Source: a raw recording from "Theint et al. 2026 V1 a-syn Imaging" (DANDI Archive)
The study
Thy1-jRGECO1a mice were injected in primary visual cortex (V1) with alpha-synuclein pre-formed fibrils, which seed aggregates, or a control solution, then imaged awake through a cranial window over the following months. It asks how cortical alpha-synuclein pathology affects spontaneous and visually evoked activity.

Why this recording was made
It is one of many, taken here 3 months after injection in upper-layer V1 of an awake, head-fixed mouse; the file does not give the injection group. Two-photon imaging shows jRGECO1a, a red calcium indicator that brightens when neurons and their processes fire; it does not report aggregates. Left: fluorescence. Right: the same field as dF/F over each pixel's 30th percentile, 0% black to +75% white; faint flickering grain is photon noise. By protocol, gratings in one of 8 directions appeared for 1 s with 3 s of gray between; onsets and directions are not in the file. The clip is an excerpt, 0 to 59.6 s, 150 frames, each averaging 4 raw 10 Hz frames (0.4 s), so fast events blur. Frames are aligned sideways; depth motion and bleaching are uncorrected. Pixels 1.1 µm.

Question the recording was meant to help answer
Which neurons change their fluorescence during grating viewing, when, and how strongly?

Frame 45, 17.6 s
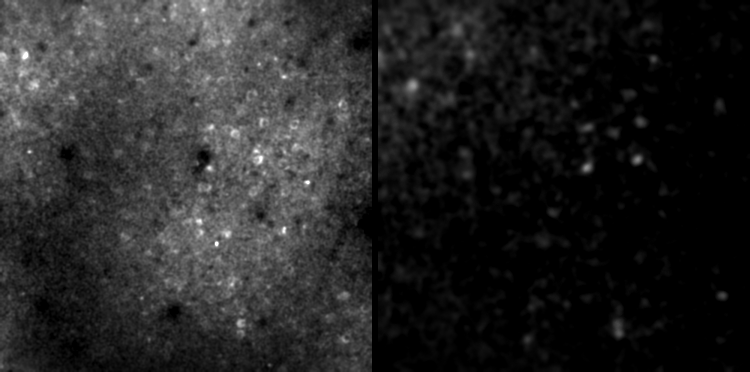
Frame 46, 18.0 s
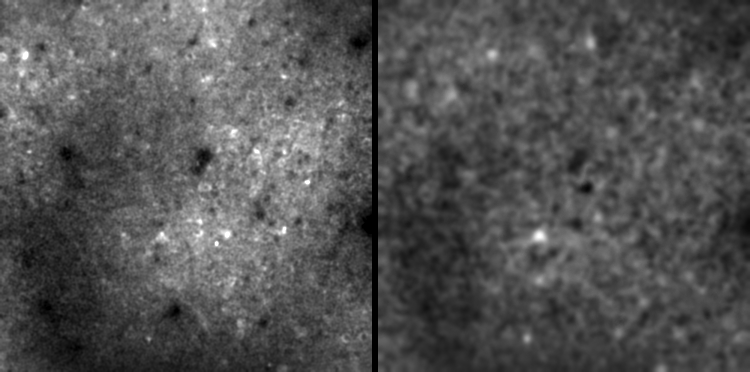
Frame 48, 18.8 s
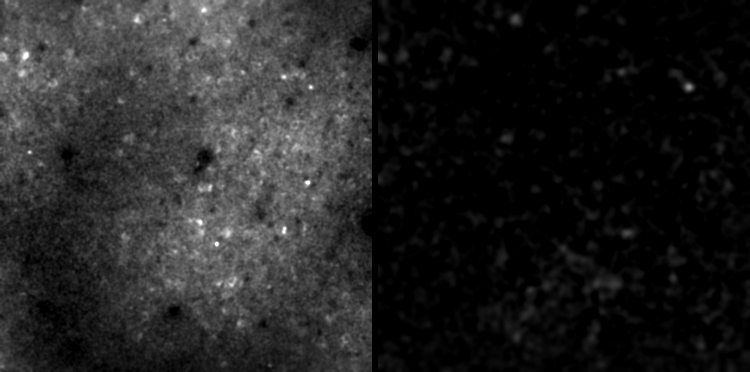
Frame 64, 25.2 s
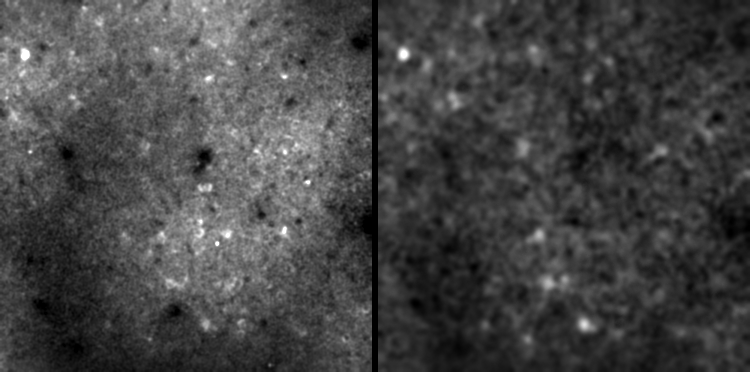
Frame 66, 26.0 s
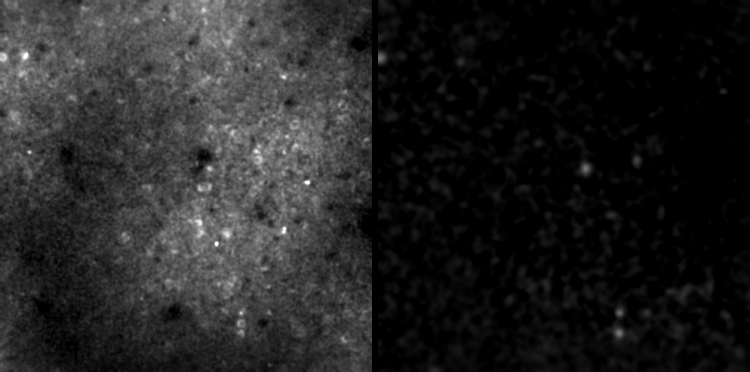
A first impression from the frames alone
The same chain of separated neurons lights together again and again, as if one assembly is being recalled. The notes describe changing sets of neurons, but matching positions between frames shows a repeat. At 11.6 s four places are lit in one diagonal: the upper-left soma (faint), a cell below and right of it, a cell left of the central vessel, and the soma just below that vessel. At 44.0 s the same four are lit. At 23.6 s the second and fourth recur, with a faint signal at the third. At 45.6 and 47.6 s the first three recur, and at 49.2 s the first two return strongly with the fourth weaker. Surrounding neuropil is mostly dark, so a shared field-wide lift does not explain the grouping. Recurring co-active ensembles are known in mouse V1. What would be notable is the same members returning about 12, 20 and 4 to 5 s apart, with members dropping in and out. They could share a direction preference, connect to each other, or share an input. Inference: one functional group. The positions were matched by eye on selected frames, so chance overlap must be tested.

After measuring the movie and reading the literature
Two distant V1 neurons brighten together, even in darkness
Of four visual-cortex neurons that seemed to light up together again and again, only 1 of their 6 pairings, two cells about 170 µm apart, stayed strongly linked when the same mouse faced a black screen; the other links were seen only in the grating recording.

The first reader saw four neurons on a diagonal in mouse V1 light together repeatedly and proposed one recalled assembly. The tests that would settle a cause cannot be run: stimulus directions, locomotion, pupil, wiring and injection group are all missing.

The cells are real and the reported members are raised at the reported frames, but all four exceed z 3 together in only 2 of the 6 frames. The run from 44 to 49 s is one bout of about 6 s, not several returns, and other cells are active too. The four correlate above shifts by whole 4 s cycles (mean r 0.49, p=0.0003), yet about 770 other quadruples do as well, and without the bout cell A has little link to the rest.

The deciding test is the black-screen recording of the same field (r=0.97), independent of how the chain was chosen. There 1 of 6 pairs survives. B and D, 171 µm apart, rank first of 10,036 distant pairs (r 0.72), after ranking fifth with gratings (0.66); the other five pairs are at chance although A and C remain active. The pair holds in both halves of both movies and in first differences. A third cell outside the chain correlates with both, but it was noticed afterwards.

Some measurements weaken this. Removing five population components lowers B-D to 0.46 and 0.49. Counted as discrete peaks, 5 of 11 B peaks meet a D peak in each movie: none of 135 shifts does as well with gratings, but 6% do in the dark. Part of the coupling may therefore be a shared state.

Could processing create it? Four-frame averaging blurs order and could merge events up to 0.4 s apart, and a one-minute excerpt limits the number of events. Neither would make one distant pair stand out in two separate recordings. The dF/F display was not used for traces. Neuropil, in-plane motion and static spots do not remove it, and D's change is ring-shaped. Late depth drift exists but the pair is as strong before it.

A 4 s rhythm peaks in 80 of 144 ROIs with gratings and 7 of 144 in the dark, so visual responses are present. C shows it strongly with gratings and not in the dark, and its coincidences with B go from 7 of 11 to 1 of 11: shared visual drive may explain C, but not B-D.

Groups spanning spontaneous and evoked activity in mouse V1 are described in PMC8376248. The preprint could not be opened. This is one ordinary instance, in one field of one mouse, smaller than first described.

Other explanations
1. Shared visual tuning makes the chain, about 20%. For: a 4.0 s component is the local maximum in 80 of 144 ROIs with gratings and 7 of 144 in the dark (chance 1 in 9), in 4 of 4 grating movies and 0 of 2 dark ones; C has strong 4 s power only with gratings. Against: B-D is as strong in the dark. It may well explain C, whose coincidences with B (7 of 11) vanish in the dark (1 of 11). Direction test cannot be run.
2. Shared behavioural state or wider population activity. Not excluded: 5 population components remove part of B-D and most of every other chain pair (AB 0.15, BC 0.13, CD 0.21, AC 0.12, AD -0.04). This is a possible cause of the coupling, not an alternative to it.
3. Chance and selection by eye: under 5% for B-D (max over all shifts 0.20 and 0.26; the dark movie is an independent test), about 50% for A's membership.
4. Depth motion or plane drift: under 5% for B-D. Against: static spots do not explain it and D's change is ring-shaped. For: the field drifts after about 48 s, and one spot correlates 0.25-0.33 with B or D in three of four comparisons. In-plane residual is at most 0.4 px.
5. Neuropil: under 5% for B-D (r 0.67-0.74 for coefficients 0 to 1, both movies). It did create apparent A-C and C-D coupling in the dark (0.38 and 0.40 uncorrected, -0.06 and 0.14 corrected).
6. Alpha-synuclein: cannot tell.

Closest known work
Nearest opened: PMC8376248 (passages), Long-term stability of cortical ensembles. Same: co-active groups in spontaneous and grating-evoked two-photon recordings of layer 2/3 mouse visual cortex, tested by circular shifts; it states that stimuli may reactivate ensembles already present in spontaneous activity (citing Miller et al. 2014). Different: GCaMP6, six mice, weeks; here one jRGECO1a field, one minute per condition. Left as new: only this instance, nothing in principle.
PMC8643497 (opened in passages): fibril-seeded mice, somatosensory cortex; pairwise correlations raised during whisking, no difference when stationary. Group statistic, no recurring identified cells.
PMC11015011 (not opened, abstract): stimulus-specific ensembles in awake mouse visual cortex.
PMC4725109 (not opened, abstract): pairwise correlations in cat V1.

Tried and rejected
Four-cell p-value as proof of an assembly: rejected; it rests on B-D, B-C and one bout, and the dark four-cell mean of 0.26 is carried by B-D and neuropil. Whole-population recall: rejected; with the four left out, events 30/60, 30/111 and 60/111 resemble each other at the 44th, 92nd and 67th percentile of frame pairs of equal phase lag. A core of three counted by events: not firm (B and third cell 2 of 11). Matching the 1-month field: failed. Order within an event: seen once at frames 29-30, not resolvable at 0.4 s.

